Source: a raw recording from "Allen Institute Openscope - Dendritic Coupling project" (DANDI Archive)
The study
Awake head-fixed mice, free to run on a wheel, watch Gabor-patch sequences and natural movies whose learned patterns are sometimes violated. A dual-beam two-photon mesoscope records two depths of visual cortex at once, to study coupling between apical dendrites and cell bodies.

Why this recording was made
It is one of many sessions and was not chosen for what it shows. Male mouse 690226 (Cux2-CreERT2;Camk2a-tTA;Ai93, 164 days old), primary visual cortex; GCaMP6f in layer 2/3 pyramidal neurons, brighter when calcium rises with activity. Left: nominal depth 48 µm, aimed at apical dendrites (may include upper somata). Right: 184 µm, aimed at cell bodies. A bright cell can ghost at the same spot in the other panel. Gabor sequences run throughout (four 0.3 s images, then 0.3 s blank, every 1.5 s); violating sequences at 7.8-12.0 s and 36.4-39.1 s. Running speed is about 0-1 cm/s. The clip is a 50.11 s excerpt of 160 frames, each averaging 3 raw frames taken at 9.5 Hz (about 0.3 s), so faster changes are blurred. Motion-corrected and denoised by the authors; fixed contrast set separately per panel, gamma 0.7. Scale not recorded; the view may be rotated or mirrored.

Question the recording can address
What activity, if any, appears at each depth, and does it relate to the other depth or to regular and violating sequences?

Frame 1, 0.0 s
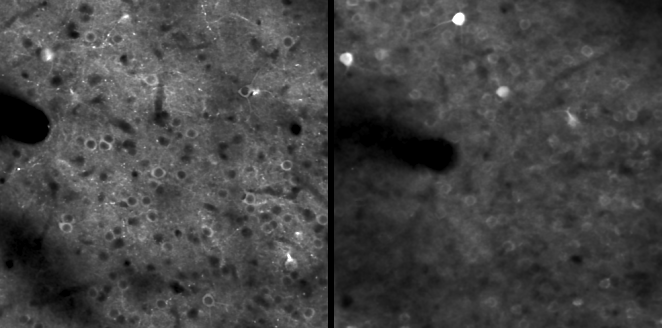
These are layer 2/3 pyramidal neurons in the primary visual cortex of an awake, nearly stationary mouse. Each neuron gathers visual drive mostly on its basal and proximal dendrites, while its apical tuft near the surface also receives feedback and other long-range input. Spikes or strong dendritic depolarization let calcium in, and GCaMP6f brightens within a fraction of a second. Imaging two depths asks whether dendrites and somata become active together, and whether a violated Gabor sequence changes that.

The shallow plane is not purely dendritic. It holds many somata, with cytoplasmic GCaMP ringing a dark nucleus, and one in the close-up sends out thin processes. Around them, fine neurites and bright puncta lie in a hazy neuropil of unresolved dendrites and axons. Small dark gaps are probably unlabelled cells, and the large voids are blood vessels, which also shadow tissue below.

Most somata in both planes are dim rings, consistent with low calcium and sparse firing. A few deep cells are bright throughout, with no dark nucleus. They may be firing, but filled nuclei more often mean heavy indicator expression or poor health, and only change over time can tell. One faint deep soma matches the position of a bright shallow cell and may be its ghost.

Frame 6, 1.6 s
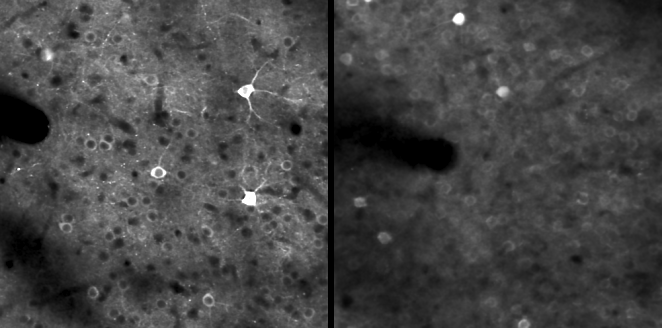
Three shallow layer 2/3 neurons become active in a staggered order, probably each firing several spikes: in this kind of mouse, imaging whole populations misses more than 90% of isolated single spikes [PMC8060029]. The central-right cell brightens abruptly by 0.9 s and saturates by 1.3 s. The upper-right cell above it starts in the same 0.9 s frame but climbs more slowly, reaching its brightest at 1.6 s, and a third, to their left, brightens only at 1.6 s. In the first two, proximal dendrites light up along with the soma, as expected if back-propagating spikes open calcium channels there, although 0.3 s frames cannot show which led. Also at 0.9 s, a curved dendrite-like process near the large vessel and pieces beside the central vessel flicker on without a bright soma of their own.

In the deep plane, a bright soma near the edge loses half of its calcium signal by 0.9 s and about three quarters by 1.6 s, so contrary to my earlier suspicion it was a decaying transient. Two others stay bright, still ambiguous. Two different deep somata rise at 1.6 s without bright shallow partners, but faint deep signals beneath the two brightest shallow cells are probably ghosts. Only regular sequences are playing, so this is sparse activity without any violation.

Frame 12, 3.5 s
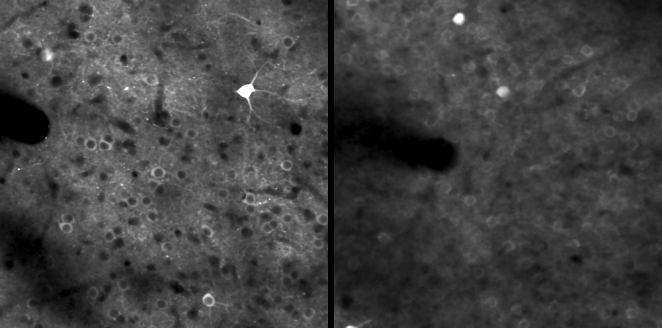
The shallow neurons take turns: earlier transients decay while others begin, which suggests sparse, brief bursts rather than a population-wide response. The central-right cell and the cell to its left fade to rings within about a second, as calcium is cleared and GCaMP6f releases it. The upper-right neuron instead flares again at 2.5 s, probably from renewed spiking. Its dendrites dim by 3.5 s while its soma stays bright, consistent with thin processes clearing calcium faster, though somatic saturation hides its decay. A lower cell near the bottom edge rises with that second flare, peaks at 2.5 s, then fades, so the two may briefly have shared input.

Near the large vessel, the curved process, a vertical segment and the pieces beside the central vessel light up together at 2.2 s, more strongly than at 0.9 s, and are nearly gone by 2.8 s. Such matched timing suggests branches of one neuron. No soma in view clearly explains them, and the bright deep cell near the top shows no dendritic rise then, so they could carry a local dendritic event or back-propagating spikes from an unseen cell.

The deep somata active at 1.6 s fade, and one at the bottom edge appears from 2.8 s. Two others stay steadily bright, favouring high expression or poor health. Sequences are still regular.

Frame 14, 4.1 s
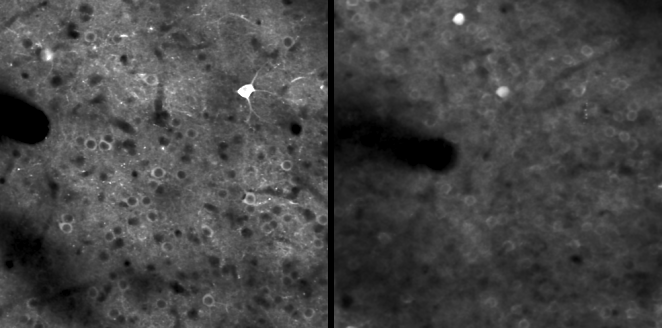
Activity now shifts from cell bodies to fine processes in the shallow plane. The lower shallow neuron falls back from a bright ring to near its resting level by 4.1 s, and the deep soma at the bottom edge fades too. No shallow soma clearly replaces them.

At 4.1 s, a curved process beyond the upper-right neuron and several short segments and puncta near the top brighten within one frame. Beside the lower-right vessel, one bright punctum fades while a segment farther along brightens from 3.8 s. Neighbouring somata keep their outlines, so a focus shift is unlikely to explain all of this. These may be tuft branches of neurons lying deeper, or labelled axons; spikes and local dendritic events cannot be separated here.

A short row of deep puncta brightens below the upper-right neuron's descending dendrite. It rises only as that dendrite dims, having stayed faint when the dendrite was brightest at 2.5 s, so it is unlikely to be a ghost and may be a deep process running toward the surface. The upper-right soma remains saturated. Regular sequences continue, so none of this reflects a violation.

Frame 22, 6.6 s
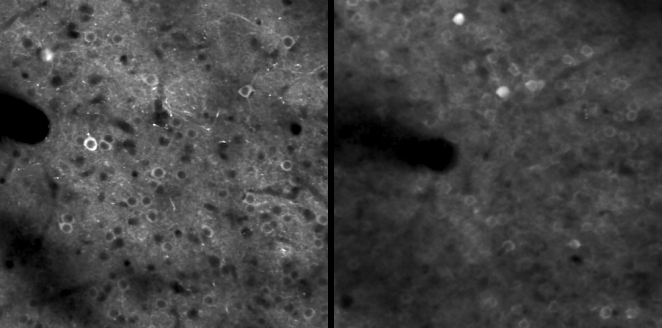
Many cells and processes become active almost together at 5.4 s, the most coordinated event so far. About 10% of the active spots at each depth switch on in that one frame, including several deep somata without bright shallow somata above them. The field neither shifts nor defocuses, so shared input is likelier than movement of the tissue; the mouse's slight wheel movement at 2.5-5.0 s suggests a change in arousal as one possible source. Most cells still stay dark, so the response remains sparse.

The upper-right shallow neuron meanwhile stops bursting: it is still saturated at 4.4 s, but by 5.0 s calcium has fallen enough to reveal its dark nucleus, and it is a dim ring by 6.6 s. A cell of the pair beside the large vessel then probably fires, its ring brightening by 6.3 s while its neighbour barely changes, so that drive is cell-specific.

One deep soma at lower right is bright by 5.4 s and fading by 6.3 s, and short shallow segments laterally offset from it follow much the same course. They could be its apical tuft invaded by back-propagating spikes, but one coincidence during such a shared event cannot show this. Another segment, beside the shallow pair, lights at 5.4 s and fades before that cell brightens, arguing against simple spread from its soma. Sequences remain regular.

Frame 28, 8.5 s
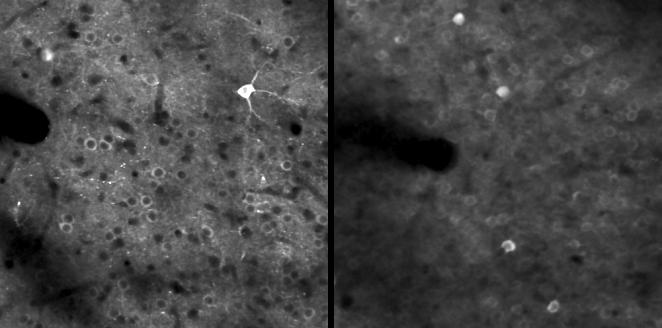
The upper-right shallow neuron starts a second burst after about two seconds near rest. Its soma brightens at 8.2 s and is saturated by 8.5 s, when at least three proximal dendrites are lit out to the nearest branches. Calcium entry through much of the visible arbor is what back-propagating spikes would produce. This begins just after the violating sequence starts at 7.8 s, but the same cell burst during regular sequences, so the timing may be chance.

Just before the violation, at 7.6 s, the curved process and the pieces beside the central vessel flicker again while the top deep cell's dendrite stays dim. A deep soma below the vessel jumps from dim ring to bright between 7.6 and 7.9 s, too close to the violation's onset to call a response. Two deep cells near the bottom edge rise earlier, by 6.9 and about 7.6 s. The vessel-side shallow cell decays, then rises briefly again at 7.9 s.

Below that pair, a beaded row of puncta brightens again from 7.6 s, as it did more weakly around 2 and 5.4 s, and resembles axonal varicosities more than a smooth dendrite. No population-wide surge accompanies the violation so far.

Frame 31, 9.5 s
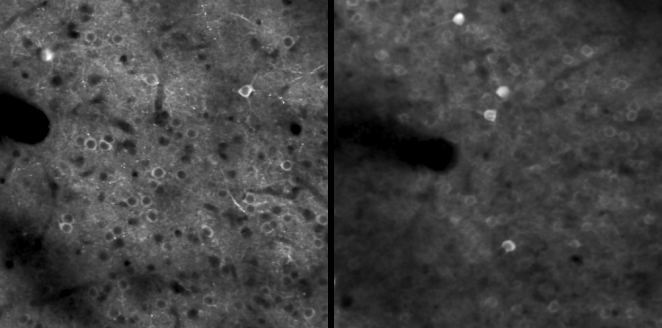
The upper-right shallow neuron ends its second burst, and its dendrites again lose calcium before its soma. Most of the arbor is dim by 8.8-9.1 s, while the soma takes until 9.5 s to return to a ring. A distal process near the edge, roughly in line with this cell's upper branch, instead brightens at 9.1 s. It could be a local dendritic event, or simply belong to another neuron.

A deep soma beside the steadily bright central one probably fires a short burst, climbing from a dim ring at 8.5 s to a peak at 9.1 s, then declining. No shallow soma lights above it, so this is not a ghost. The bottom-edge deep cell falls back by 8.8 s.

The beaded row below the vessel-side pair mostly fades by 9.1 s, so its brightness was transient activity. A straight neurite at centre-right emerges at 9.1 s and is bright by 9.5 s, without a visible active parent soma. During the violating sequence, activity remains sparse and unsynchronized.

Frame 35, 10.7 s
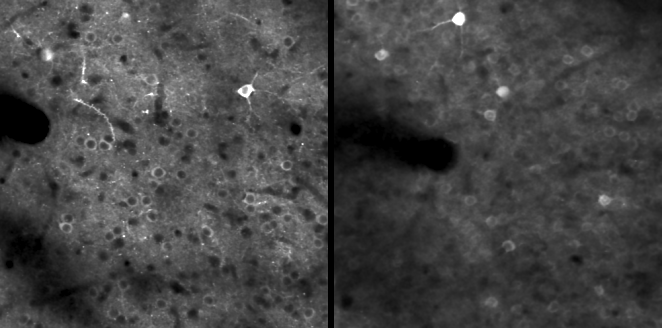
A deep neuron and a scattered set of shallow dendrites become active together at 10.7 s, a candidate for soma-to-tuft coupling that needs caution. The steadily bright deep soma near the top saturates and two of its dendrites light up, so my suspicion of poor health looks wrong: it responds, although its high baseline may still reflect heavy expression.

In the same frame, a long curved process above the vessel-side pair, a vertical segment and short pieces beside the central vessel brighten, again as one set. The curved process's spine-like roughness favours dendrite over axon. These segments do not match the deep cell's lit dendrites, so they are not its ghosts, though a spot directly over its soma may be. They could be its back-propagation-invaded tuft, but no trunk is traced, and they already lit at 2.2 and 7.6 s while that cell's dendrites stayed dim. Two other deep somata also rise now, so this may be a shared event.

At 9.8 s, three neighbouring deep somata below the vessel are lit together, then decay. The upper-right shallow neuron starts a third burst from 10.4 s. The distal process near it was bright at 10.1 s, while that soma rested, and dims as it fires, so it probably belongs to another cell. The violation continues, but one coincident frame does not establish a response.

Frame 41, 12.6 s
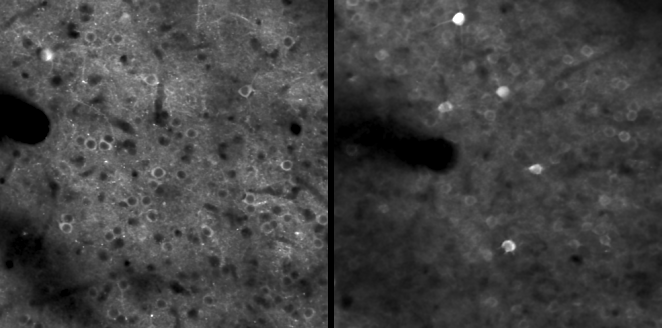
The shallow dendrites finish their transient: the curved process and the segments beside the central vessel peak together at 11.0 s, then largely fade by 12.0 s. Their shared time course fits branches of one or a few neurons, but their parent is now less certain. The bright deep neuron's dendrites also peak at 11.0 s but have lost most of their signal by 11.3 s, when the shallow processes are still close to their peak, and its soma stays saturated. A second deep soma, at upper left, is also bright at 10.7-11.0 s and faint by 11.7 s. It dims while the shallow cell directly above remains bright, so its signal is not simply that cell's ghost, as I suspected for a deep soma there.

The upper-right shallow neuron ends its third burst, returning to a ring by 12.6 s. Regular sequences resume at 12.0 s, and other deep neurons become active: one at centre-right by 12.3 s, then one below it and one just above the vessel by 12.6 s. No comparable burst of shallow dendrites accompanies them, so their tufts may be out of plane or weakly invaded. This could be a response to the change in sequence or ordinary turnover.

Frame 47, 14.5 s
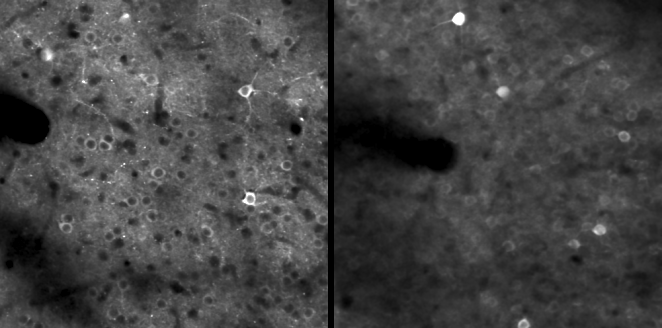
The top deep neuron and the shallow curved process are both active again, but not in step, so this does not strengthen the case for soma-to-tuft coupling. The deep soma is too saturated to read, but its dendrite brightens to a peak at 13.9 s, and the shallow spot directly above it, its probable ghost, brightens too, suggesting a fresh calcium rise. The curved process and vertical segment light up only at about 14.2-14.5 s, when the deep dendrite is already fading. Those shallow branches share a time course once more and so probably share a parent, but no trunk links them to this cell.

At 14.5 s the upper-right shallow neuron starts a fourth burst, its dendrites lit. The central-right neuron below it, hugging a vessel, saturates in the same frame after a slight rise from 13.5 s. Three deep cells on the right and one at the bottom edge also brighten about then, possibly reflecting shared input.

The deep cells active at 12.6 s faded within about a second. A branched piece at lower right flared at 12.9-13.2 s and largely faded by 13.9 s. It lit at 0.0 and 9.1 s too, capping a dimly filled soma at 0.0 s, so it is probably the apical trunk of a cell just below the plane. The beaded row re-emerges from 13.2 s.

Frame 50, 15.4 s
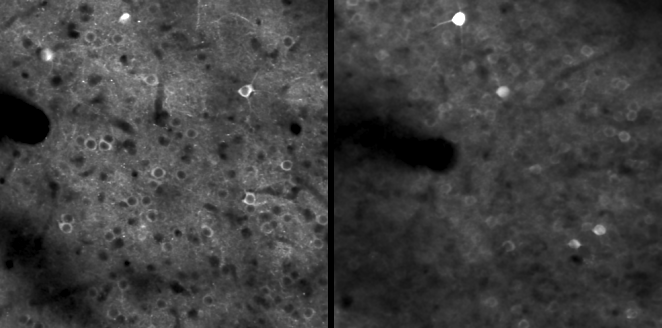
The proposed pairing between the top deep neuron and the shallow curved process weakens further, because the two now part ways. The curved process and vertical segment fade by 14.8-15.1 s, while the deep cell's dendrite, dim at 14.5-14.8 s, brightens a second time at 15.1 s and its probable shallow ghost exceeds its earlier peak. If that process is its tuft, this renewed calcium rise failed to invade it, perhaps through weaker back-propagation or local inhibition. It more simply belongs to another neuron.

The upper-right shallow neuron peaks at 14.8 s, then loses calcium from its dendrites before its soma, as in earlier bursts. The vessel-hugging neuron decays from 14.5 s to a moderately bright ring by 15.4 s, so their shared onset does not give matching peaks.

The deep cells also separate: the bottom-edge cell fades by 15.1 s, one at the right peaks at 14.8 s, one just above the vessel also peaks then, and both cells of the lower-right pair peak at 15.1 s although one rose a frame or two before the other. Any shared input therefore did not sustain a synchronized response. Sequences remain regular.

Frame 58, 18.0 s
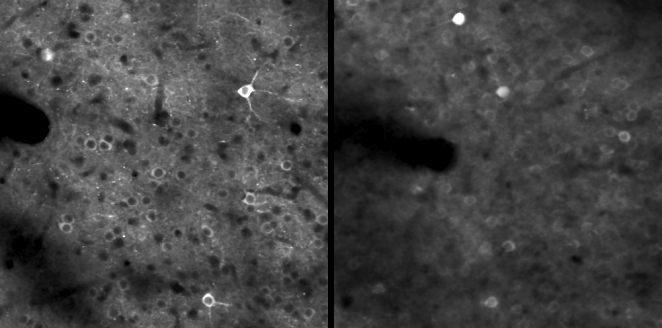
The upper-right shallow neuron returns to rest, then starts a fifth burst. Its soma is a dim ring from 16.4 to 17.6 s, then brightens in one frame at 18.0 s with three dendrites lit, again fitting back-propagating spikes. The lower shallow neuron near the bottom edge brightens in the same frame, its proximal processes lit. These two also flared together at 2.5 s, hinting at shared input. The vessel-hugging neuron instead flares at 17.3 s and is fading by 18.0 s, so it need not fire with the upper-right cell, as it did at 14.5 s.

The top deep neuron loses calcium: its dendrite and probable shallow ghost dim together. The curved process, vertical segment and pieces beside the central vessel nevertheless flicker at 17.3 s, another event they do not share with it. The deep lower-right pair fades, while a right-hand cell and a bottom cell rise by 17.6 s.

Beside the central vessel, puncta bright from 16.4 to 17.0 s mostly fade by 18.0 s without a bright soma nearby; they could be axonal boutons or dendrite fragments. The deep puncta below the upper-right neuron's descending dendrite return at 17.6 s, before that dendrite lights, again unlike a ghost. Sequences stay regular.

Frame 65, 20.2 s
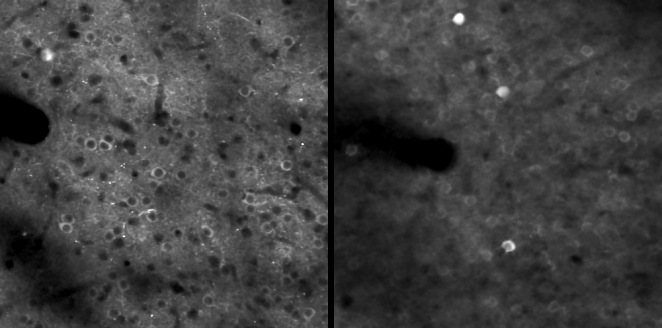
The upper-right shallow neuron ends its fifth burst while activity moves to other cells and fine processes. Its soma stays saturated through 18.3 s, its dendrites dim by 18.6 s, and it is a faint ring by 19.5-19.9 s, the same dendrite-first clearance as before. The lower shallow neuron, bright alongside it, is already dim by 18.6 s, so their shared bright phase does not end together.

The deep soma below the vessel that was active at 7.9 and 12.6 s fires again, and its close neighbour joins it at 18.6 s. The neighbour fades by 19.5 s, but the first cell dips and climbs to an equal second peak at 20.2 s, probably a second round of spiking. At 20.2 s a short shallow process hugging a quiet soma lights up, with puncta and a segment nearby. It could be dendrite invaded from that deep cell, but it is offset, untraced and was not comparably lit at the equally strong 18.6 s rise.

A straight process at the top edge is active only at 18.6-18.9 s, with no visible parent. Sequences remain regular.

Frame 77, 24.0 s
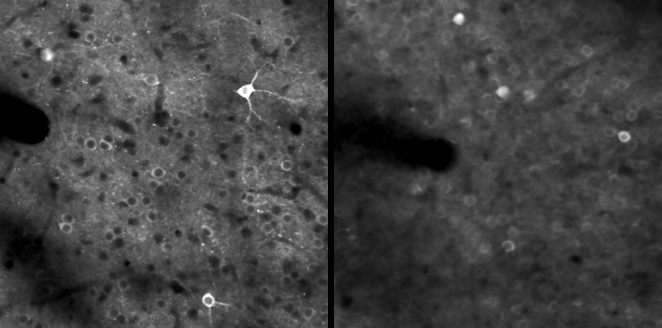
The upper-right shallow neuron begins a sixth burst after nearly four seconds near rest, and the bottom-edge shallow neuron fires with it. By 23.3 s both have brightened with processes lit, and both are brighter at 24.0 s, the bottom cell after a brief dip, so calcium entry probably outpaces clearance through renewed spiking. The upper-right cell's dendrites light while its nucleus is still dark, fitting back-propagating spikes. The bottom cell is the lower one that was bright with it at 2.5 and 18.0 s, so their joint firing has now repeated, hinting at shared input.

Before this, the population is quieter. The deep cell below the vessel and the shallow process that lit with it both fade by 20.8 s, compatible with coupling but still untraced. A deep upper-left soma flares at 20.8 s and a shallow corner cell at 21.4 s, each largely fading within about 0.6 s. Two deep cells brighten by 24.0 s without bright shallow partners above them. Sequences are regular, so joint firing needs no violation.

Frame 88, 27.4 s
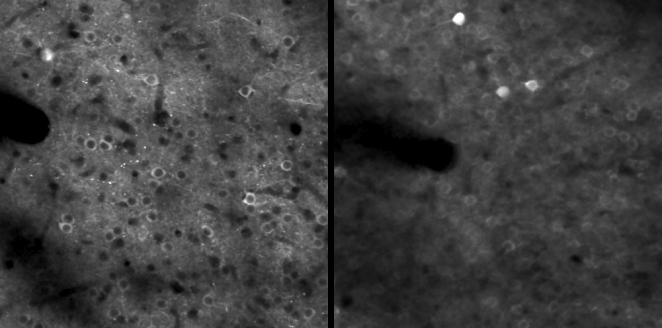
The upper-right shallow neuron probably fires in two rounds within its sixth burst. Its soma begins to decline by 25.2 s, refills with calcium at 25.5-25.8 s as its proximal dendrites recover slightly, then falls to a ring by 26.8 s. At 24.6 s a segment at the far end of its right-hand branch is brightest while the proximal dendrite dims. That could be a local dendritic event, or another neuron's process crossing there. The bottom shallow neuron fades by 25.2 s, so any shared input did not sustain both cells.

The vessel-hugging neuron is the only bright shallow soma to flare at 26.8 s, and it is declining by 27.4 s. Puncta beside it lit at 24.6 s, while its soma was quiet, so those were not simply its back-propagating spikes.

The top deep neuron's soma saturates again from 25.5 s, but its dendrite is only faintly raised, and the curved process above the vessel-side pair stays quiet. With so weak a dendritic signal, that absence says little about their pairing. At 27.4 s the beaded row returns, a straight neurite lights at right, and the deep cell beside the central bright one peaks. Sequences remain regular.

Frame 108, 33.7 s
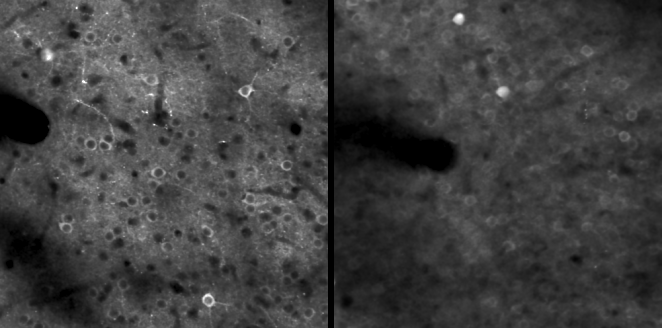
The upper-right and bottom-edge shallow neurons become active together twice more, which strengthens the case for common input, though a shared state of arousal would look the same. At 29.9-30.2 s both brighten modestly, just after the vessel-hugging neuron peaks at 29.6 s. Both are near rest at 31.5 s, then brighten from 32.5 s and jump together at 33.1 s, with proximal processes lit; they are still bright at 33.7 s. A branch-like process beside the bottom neuron and a straight central neurite flare together at 32.8 s, then largely fade while that soma stays bright, so they probably belong to other cells.

The curved process and vertical segment brighten from 30.6 s, peak at 30.9 s, subside, then flare at 33.7 s with pieces beside the central vessel, again favouring a common parent. The top deep neuron is unlikely to be that parent: its dendrite flares at 27.7-28.1 s without them, and stays at baseline through both of their flares.

Scattered deep somata, including one near the top and one at the edge, light around 29-30 s alongside these shallow cells and soon fade. Sequences remain regular.

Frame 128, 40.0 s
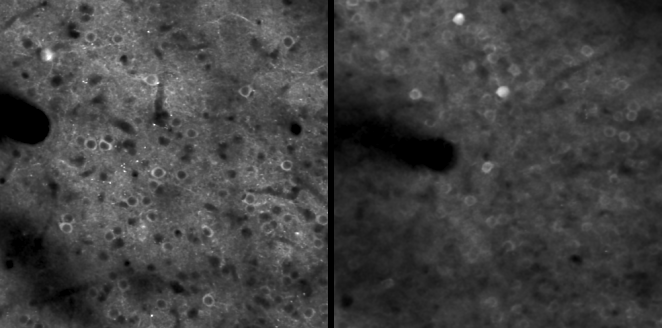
The upper-right and bottom-edge shallow neurons become active together yet again, which strengthens the case for shared input. The bottom cell is dim by 34.7 s while the upper-right one, refilled at 34.0 s, is still bright, so their decays differ, as before. Both are rings at 37.8 s, bright with proximal processes lit at 39.1 s, and near rest again by 40.0 s. This falls at the end of the violating sequence, but their earlier joint bursts came during regular sequences, so it cannot be credited to the violation.

The violation again produces no visible population surge. Two deep somata bright at 35.9 s, before it began, are faint by 36.9 s. At 36.9 s an elongated structure below the vessel-side pair, long faint, flares without a bright parent soma and partly fades by 37.8 s, when few cells are active. It curves along the rim of a dim round body, so it may be the edge of a soma. The straight central neurite lights again at 38.5-38.8 s, without the bottom-edge branch it accompanied at 32.8 s.

By 40.0 s, with regular sequences back, the puncta below the vessel-side pair return, again resembling axonal varicosities. Three deep somata brighten then without matching shallow changes above them, so they are unlikely to be ghosts.

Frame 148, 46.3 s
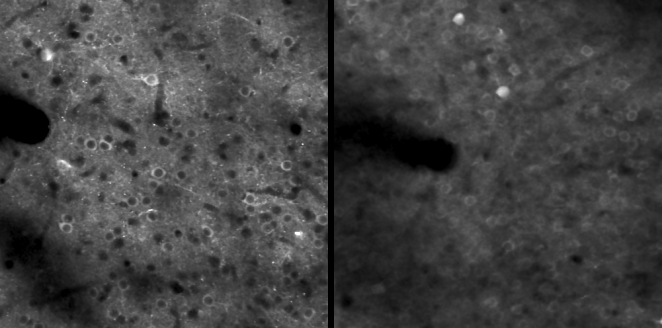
A different shallow neuron, at the end of the narrow central vessel, fires alone, probably a short burst, while the upper-right and bottom-edge neurons show no strong joint burst. At 42.2 s its cytoplasm and leftward dendrite are bright around a still-dark nucleus, fitting back-propagating spikes. By 43.2 s it has mostly cleared its calcium, and at 46.0 s it rises briefly to about the same level, so it probably fires again before decaying at 46.3 s. The vessel-hugging neuron at centre-right stays near rest.

Deep activity also passes between cells. One soma beside the steadily bright central cell is lit at 41.0 s, then several scattered somata at 43.2 s, and these are dim again by 44.1 s. Their shared timing could reflect common input during regular sequences.

The puncta below the vessel-side pair lose their signal after 42.2 s. The elongated structure beneath that pair, first bright at 36.9 s, is active in repeated flares at 40.6, 43.5 and 46.0 s, as a neuron firing intermittently would be. At 44.8 s the straight central neurite flares with a weaker rise in the bottom-edge branch, repeating their joint activity of 32.8 s. A short process curving around a quiet soma lights at 45.7-46.3 s, without a bright deep soma nearby, so its parent remains unknown.

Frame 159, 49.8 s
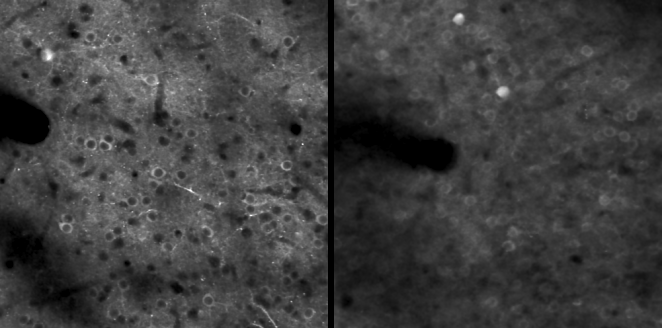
Activity remains sparse, and the bottom-edge shallow neuron bursts without an upper-right partner. Its soma and short processes light up at 47.9 s, fitting back-propagating spikes, and it is a ring again by 49.2 s, while the upper-right cell stays at rest throughout. Any input the two cells share therefore need not recruit both.

Three deep somata are lit together at 48.2-48.5 s and fade by 49.2 s, when another deep cell is brightest. Without matching bright shallow somata above them, they are not ghosts. The shallow process curving around a quiet soma lights at 49.2 s, after the brightest lower deep cell has peaked, and was already lit at 46.3 s while that cell rested. This weakens my proposed coupling between them.

At 49.8 s the straight central neurite and a branch at the bottom edge flare together, as they did at 32.8 s and more weakly at 44.8 s, now with the bottom soma near rest. They probably belong to other cells and may share input or a parent, although the neurite also lit without the branch at 38.8 s. Sequences are regular, so this coordination needs no violation.

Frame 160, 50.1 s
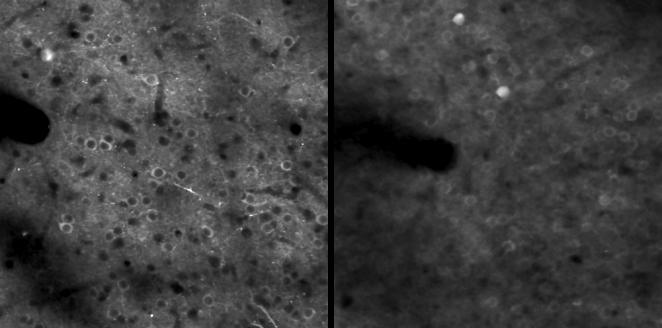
One deep layer 2/3 neuron, the upper cell of a close pair, is clearing its calcium at the end of a small transient. Its soma is modestly bright at 49.8 s, after a rise from 49.5 s, and barely above the neuropil by 50.1 s, while the ring just below changes little. The fall is therefore specific to this cell, unlike a focus shift. Such a quick loss fits a few spikes rather than a long burst, since GCaMP6f signals from a few spikes typically halve within a few tenths of a second. A tiny process beside it fades too and could be its dendrite, although no connection is visible.

In the shallow plane, the straight central neurite and the bottom-edge branch stay lit together, so their shared activity outlasts a single frame. Isolated puncta brighten near the bottom edge and lower left, possibly boutons or spines.

The excerpt thus ends during regular sequences with sparse activity, in which most cells are quiet at any moment although small groups do switch on together. Neither violation produced a visible population surge, and no deep soma was convincingly linked to a shallow tuft.

